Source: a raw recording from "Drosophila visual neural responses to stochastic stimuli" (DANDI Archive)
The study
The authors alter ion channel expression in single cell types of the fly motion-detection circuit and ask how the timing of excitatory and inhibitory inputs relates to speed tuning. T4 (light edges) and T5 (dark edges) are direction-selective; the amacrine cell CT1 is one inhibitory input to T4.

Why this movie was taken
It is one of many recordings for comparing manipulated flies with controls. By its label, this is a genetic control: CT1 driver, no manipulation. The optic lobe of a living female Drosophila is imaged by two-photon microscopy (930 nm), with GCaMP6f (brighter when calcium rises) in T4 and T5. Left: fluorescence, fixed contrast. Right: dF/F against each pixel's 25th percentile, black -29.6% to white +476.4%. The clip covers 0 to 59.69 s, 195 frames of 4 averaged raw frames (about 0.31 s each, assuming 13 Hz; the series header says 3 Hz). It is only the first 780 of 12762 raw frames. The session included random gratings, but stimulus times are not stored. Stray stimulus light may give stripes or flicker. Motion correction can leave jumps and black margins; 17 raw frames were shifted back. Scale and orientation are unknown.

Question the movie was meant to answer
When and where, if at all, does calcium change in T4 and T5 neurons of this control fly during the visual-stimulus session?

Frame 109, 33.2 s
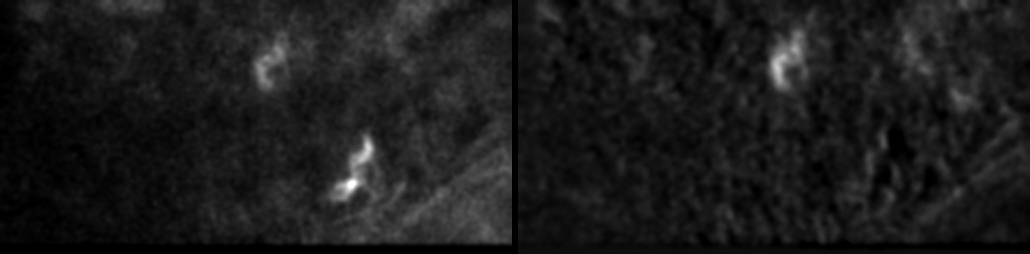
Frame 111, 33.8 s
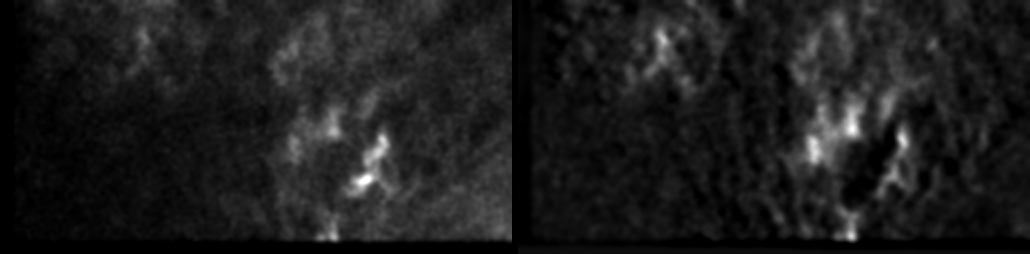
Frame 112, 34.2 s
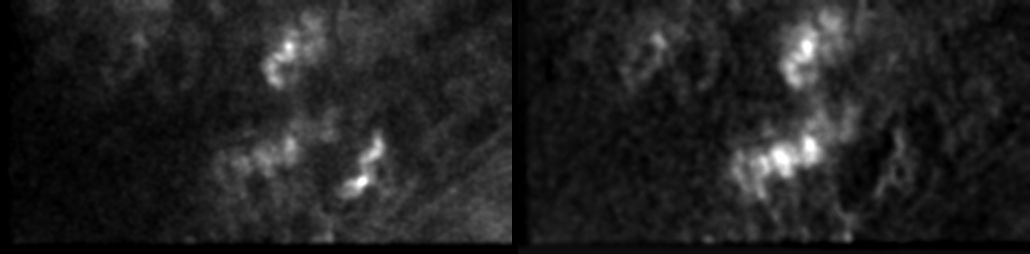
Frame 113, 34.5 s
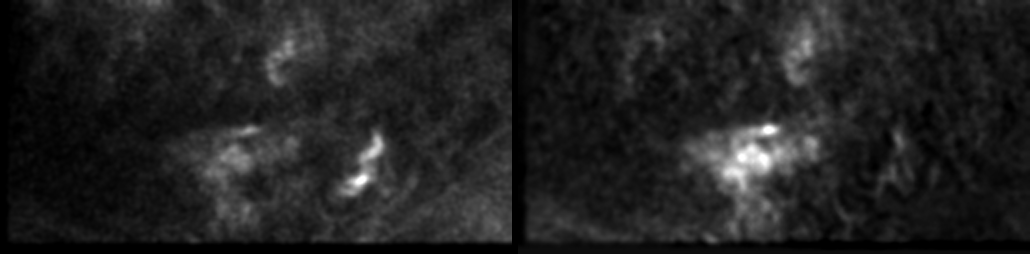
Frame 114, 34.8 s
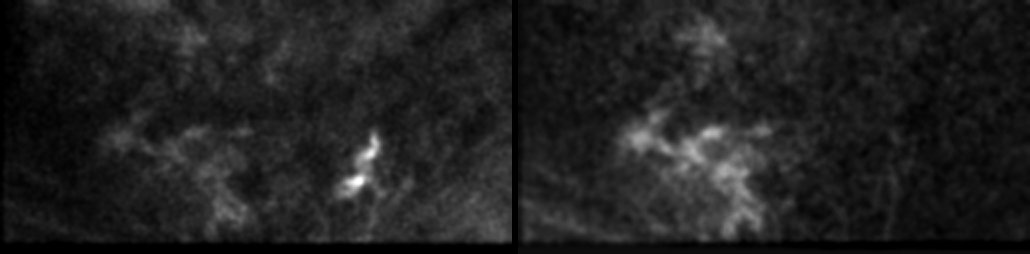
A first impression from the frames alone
Two successive fronts about 1 s apart in one group, with no clear early partner in the other group. Seen: the hook peaks at 33.2 s, dims by 33.8 s while the branched patch on its far side brightens, then peaks again at 34.2 s. A second outward series follows (34.8, 35.1, 35.7 s). Both series move outward at roughly similar pace. The row near the brilliant structures shows only the later front clearly. Inference: two contrast edges about 1 s apart, such as the leading and trailing sides of a bar, or T5 and T4 answering different features. Alternatively the hook answers stimulus onset first, and motion second. The notes record both activations but do not treat the hook and branched patch as an earlier travelling front. A depth shift could have produced the 33.8 s dip, and the branched patch may already be faintly raised at 33.2 s.

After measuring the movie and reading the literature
A patch flashes before the main wave passes
In one fly's motion-detecting neurons, one patch lights up about one second before an activity wave reaches it and lights it again; the patch fires twice but only one wave is seen, the cause is untested, and other flies show only smaller, less clear versions.

The decisive tests, a space-time plot at the raw rate and recovered stimulus times, could not be run. The cause of what follows is therefore untested.

T4 and T5 neurons tile the fly's visual field, so a moving edge should sweep a wave of calcium across their maps. The first reader saw two such waves about a second apart. I find one. A single continuous ridge crosses both active regions from right to left at about 30-34 pixels per frame. Two isolated blobs precede it, with no trail upstream and almost nothing between them.

The double firing itself is real in one patch. The hook rises to 151 %, falls to 88 % and reaches 257 % (registered frames 109, 111, 112), using the same processes each time. It does so in one of five stimulus epochs. A preset search finds a 518-pixel cluster there and none at 16 control times. The branched patch peaks twice, but largely in different pixels. The row by the brilliant structures fires once.

Processing could have shaped it in part. Each frame averages four raw frames, the dip frame is the most displaced, and over the whole hook neighbourhood the trough nearly vanishes. Averaging may have merged steps or hidden an early ridge between the blobs. Displacement does not explain the pulses, but a depth change cannot be excluded as a contributor to the dip. The excerpt holds only one sweep of this kind, so repeatability within the fly is unknown.

Other flies give a mixed answer. All five show a sweep at nearly the same frames. Two have smaller double patches, 45-86 pixels, absent at their control times; one of these is an RNAi fly. A third has similar patches but also hits at control times, a fourth is spoiled by lost frames, and a fifth has none.

I favour one edge plus overlapping processes that respond early in the epoch, inferred and only about 45 % likely. The background level alternates between epochs, as if light and dark edges took turns, which argues against a bar. But other pixels in this movie show no such step, a related set-up blocked stimulus light, and the background rise near frame 108 is clear in about three of six movies. Edge polarity is thus unproven. The hook rises near the start of two of three presumed light epochs, so a simple onset response is incomplete.

The source paper was not readable. The nearest paper opened, PMC5582866, shows T4 answering light onset and light edges, which makes an early local response unsurprising. What is left is a timing detail in one patch, of low interest.

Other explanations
1. Two contrast edges (bar leading/trailing sides, or T4 then T5), about 15 %. For: similar lead at both blobs, similar apparent pace, and smaller double patches in 2 other movies. Against: one ridge only, single-peaked row, level stays raised for about 12 s. Polarity is not proven, so not excluded.
2. Same cells answer onset, then motion (first reader's alternative), about 20 %. For: same hook pixels both times; start near epoch start. Against: silent at epoch 1, branched patch late.
3. Spontaneous or movement-linked activity before the front, about 15 %. For: largest in one fly, and displacement begins at frame 108. Against: 0 of 16 control starts in main; hook exceeds 30 % only in frames 43-45, 108-114 and 188-195. The branched patch, however, was also active at frames 63-69.
4. Focus or lateral shift making the dip, about 5 % as full cause, likely as partial cause. For: worst frame is the dip frame. Against: fading begins at frame 110, dip survives registration. A depth change cannot be measured in one plane.

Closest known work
Nearest opened: PMC5582866 (passages). Same: T4/T5 calcium, ON and OFF edges, one preferred direction per lobula plate layer; T4 answers light onset and T5 light-off. Differs: hand-drawn ROIs and averages; no double pulse in the passages read. Left as new: only the timing of one patch, about 1 s ahead of the front.
PMC10522332 (passages): T4/T5 imaging at 930 nm, 6-13 Hz, ROIs typed by light vs dark edges, screens spanning 270 degrees; averages only. It says filters blocked stimulus light from the images, which speaks against my stray-light reading if the same set-up was used here.
PMC5047565 (passages): topographic maps of T4/T5 terminals for gratings; no edge timing.
Abstracts only, not opened: PMC6338461, PMC8371135, PMC13211874.

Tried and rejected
Second ridge in the space-time plot: absent, while the same plot shows fronts in three epochs. Image shift as source of the pulses: rejected; as contributor to dip depth: kept. My first statement that no other movie repeats it was too strong: a systematic search found smaller cases in 2 of 5. Claim that background rises at frames 107-109 in most flies: withdrawn, clear in about 3 of 6. Stray light as proof of a light edge: weakened by least-responding pixels. Not possible: unaveraged 13 Hz space-time plot, recovered stimulus times, depth measurement.

